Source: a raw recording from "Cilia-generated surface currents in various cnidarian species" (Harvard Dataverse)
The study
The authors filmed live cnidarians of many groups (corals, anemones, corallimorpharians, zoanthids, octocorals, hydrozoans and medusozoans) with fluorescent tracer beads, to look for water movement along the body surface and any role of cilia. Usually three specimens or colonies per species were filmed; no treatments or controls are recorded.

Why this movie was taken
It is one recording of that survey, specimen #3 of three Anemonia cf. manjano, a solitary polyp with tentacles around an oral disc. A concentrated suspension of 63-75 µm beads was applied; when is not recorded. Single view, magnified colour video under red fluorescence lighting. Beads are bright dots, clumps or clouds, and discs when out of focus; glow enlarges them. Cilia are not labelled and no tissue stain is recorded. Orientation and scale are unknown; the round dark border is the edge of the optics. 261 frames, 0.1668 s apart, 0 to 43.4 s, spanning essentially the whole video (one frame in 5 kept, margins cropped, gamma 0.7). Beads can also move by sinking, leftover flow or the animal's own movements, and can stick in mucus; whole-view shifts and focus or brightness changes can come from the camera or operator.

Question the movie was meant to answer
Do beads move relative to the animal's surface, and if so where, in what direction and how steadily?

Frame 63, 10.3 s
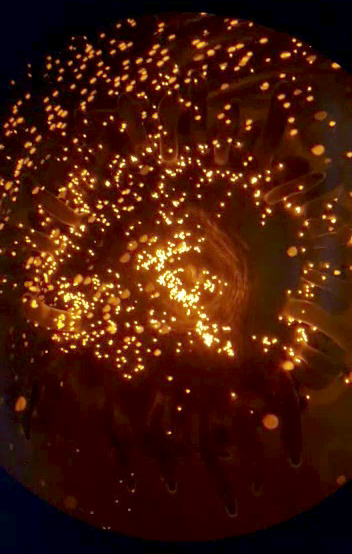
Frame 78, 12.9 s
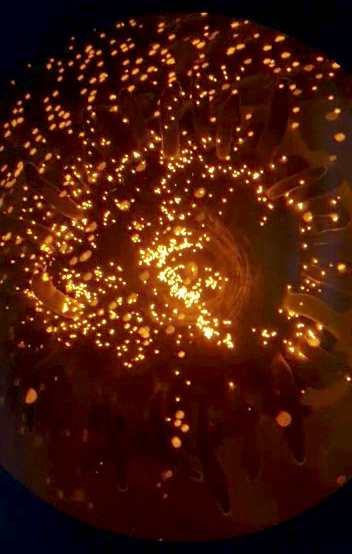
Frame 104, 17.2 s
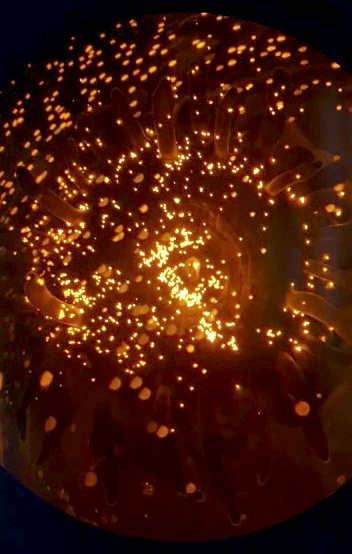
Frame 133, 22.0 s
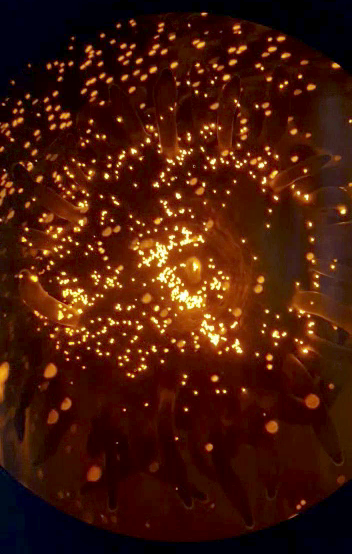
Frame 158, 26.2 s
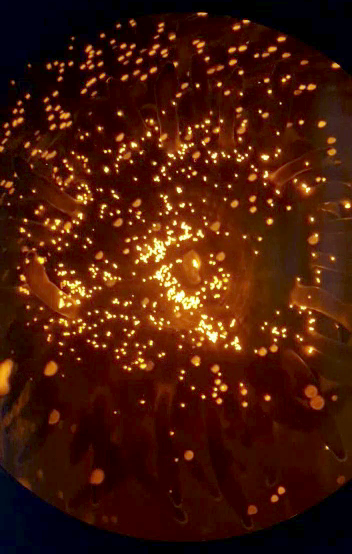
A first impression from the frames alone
A bead raft above the polyp stalls, lurches for 2-3 s, then creeps, while the streams over the disc keep an even pace. Seen: the big clump and the single large bead beside it keep their spacing and share one time course. The single bead drifts clearly from about 10 to 16 s, and both nearly stop from about 20 to 28 s. Both then jump sideways by about 55-65 close-up pixels between 28.5 and 30.9 s, and creep at about a fifth of that rate to the end. Settled disc beads shift by only about 10 pixels during the jump, and beads in the streams do not jump with it, so a view shift or skipped video would explain only a small part. The notes describe the raft as slow and rigid but not this stop-and-go. Inference: the raft is a third plane, probably a surface film, nearly uncoupled from the water below. If so, the upper stream is not simply dragged along by moving surface water. The lurch could be an air draught, an operator touch, or water displaced by the spreading animal.

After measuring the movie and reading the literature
Floating beads lurch; settled outer beads stay still
A few blurred beads that seem to float above the anemone nearly stop, are suddenly pushed sideways together and then slow down, without a matching jump in the 59 stream beads measured; the cause is unknown, and the file is a speeded-up copy of a recording labelled as another animal.

What could not be tested comes first: the depth of the beads, the effect of a covered dish or a removed film, and the full-rate video. The cause is therefore unknown, and this is one event in one recording.

The stop-and-go is real. Six large blurred objects outside the crown drift, nearly stop, and then all move right from frame 177-178. Three tracked through the whole course go from 0.5-1.3 px/s to 12-17 px/s and end at 1.4-3.1 px/s. Earlier per-frame steps never exceed 0.56 px in the two best-tracked beads, whereas the jump begins with 5 px on the left. Sixty-seven settled beads outside the crown stay within 0.04 px, so the view did not move. None of 59 moving beads makes a matching rightward step, but only one of them lies under the left part of the raft.

The raft is not rigid. Displacement falls from 32 px at the left edge to 18 px at the right, and the gap between two of its beads shrinks from 93 to 79 px.

The clock and label need correcting. The file labelled specimen #3 matches the one labelled specimen #1 at 20 of 20 sampled frames (correlation 0.93-0.997; 0.03 for specimen #2) and plays 3.49 times faster. If the slower file is in real time, the lurch decays over about 3-7.5 s. The lurch lies outside the shared excerpt, so this is no replicate. Speed-up and frame skipping sharpen the event but cannot make one layer jump alone.

A disturbance entering a surface layer from the left fits best (about 60%). Tween-80-coated beads were pipetted into surface water 1-2 cm deep over the animal, so a draught, touch, ripple or surfactant spreading are all possible and not separable.

Some measurements go the other way. A tentacle tip moves right at 6.8 px/s in the same window. Settled crown and low-side beads change velocity by about 3 px/s, as happens in 14% and 5% of other windows. Before the lurch, the raft's vertical drift mirrors the disc's in four of four beads (r = -0.77 to -0.91), though over few independent swings. The polyp's own movement therefore stays possible (about 25%). Against it, disc motion of similar size at 7-10 s brought no jump in the two raft beads trackable then.

The claim that the raft is nearly uncoupled from the water below is not established, and the claim that the streams are not dragged from above is only weakly supported. Passages read in the source paper do not mention the event. The nearest opened work outside it, on waves from a surfactant drop (PMC12291194), covers deliberate deposition without an animal. What matters most for users of the archive is that two files labelled as different specimens are one recording.

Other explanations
1) Animal movement displaced the water or surface: about 25% (raised). FOR: tentacle tip moving right at 6.8 px/s; crown and low-side beads change by about 3 px/s, strongest on the left; inverse raft-disc drift before the lurch. AGAINST: disc motion of similar size at 7-10 s brought no jump in the 2 raft beads then trackable (max step 1.7 and 1.0 px per frame); raft is several times faster than the disc; settled beads change more smoothly and mostly down-screen. The tentacle could equally have been pushed by the same disturbance.
2) Mid-water flow pulse: about 12%. AGAINST: no step in 59 moving beads; but only 1 is under the left raft, and depth is unknown.
3) View shift, splice or uneven speed-up: under 2%. AGAINST: checks. Speed-up is uniform where it could be matched (residual up to 0.08 s), which does not include the lurch.
4) Ciliary stop-and-go: about 1-3%. The beads lie outside the crown and start abruptly.

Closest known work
PMC13111671 (opened, passages, not whole): same dataset, beads as surface-current tracers. Differs: no transient of a separate layer in what I read.
PMC12291194 (opened, passages): a surfactant drop launches waves and an outward surface front on liquid in a dish, tracked with talc on the surface. Same: abrupt motion of surface particles. Differs: deliberate drop, clean dish, millisecond to second scale, no animal.
PMC7961330, PMC9934013, PMC7200650 (abstracts only): surfactant spreading, trace-surfactant stress at interfaces, and ciliary vortices at corals; none describes this.
Left as new: nothing of biological weight; one incidental event and a mislabelled duplicate file.

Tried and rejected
View shift: rejected. Duplicate frames: none. Rigid raft: rejected, gap shrinks about 15%. My own '8 of 11 raft beads': corrected to 6 objects after a tentacle tip and a double detection were found. Full uncoupling from the animal: not upheld. Step-bead screen: not specific, since main frame 39 scores as high from scattered beads, so its negatives carry little weight. Tracks C after about frame 190 and E before 160 and after 190 in a check are tracker errors, not used.
Subsampling: one frame in 5 of a file already speeded up 3.49x, so one decoded step is about 0.58 s in the other file's time. This makes the lurch look sharper and can hide fast oscillation; it cannot make one layer jump while others do not.

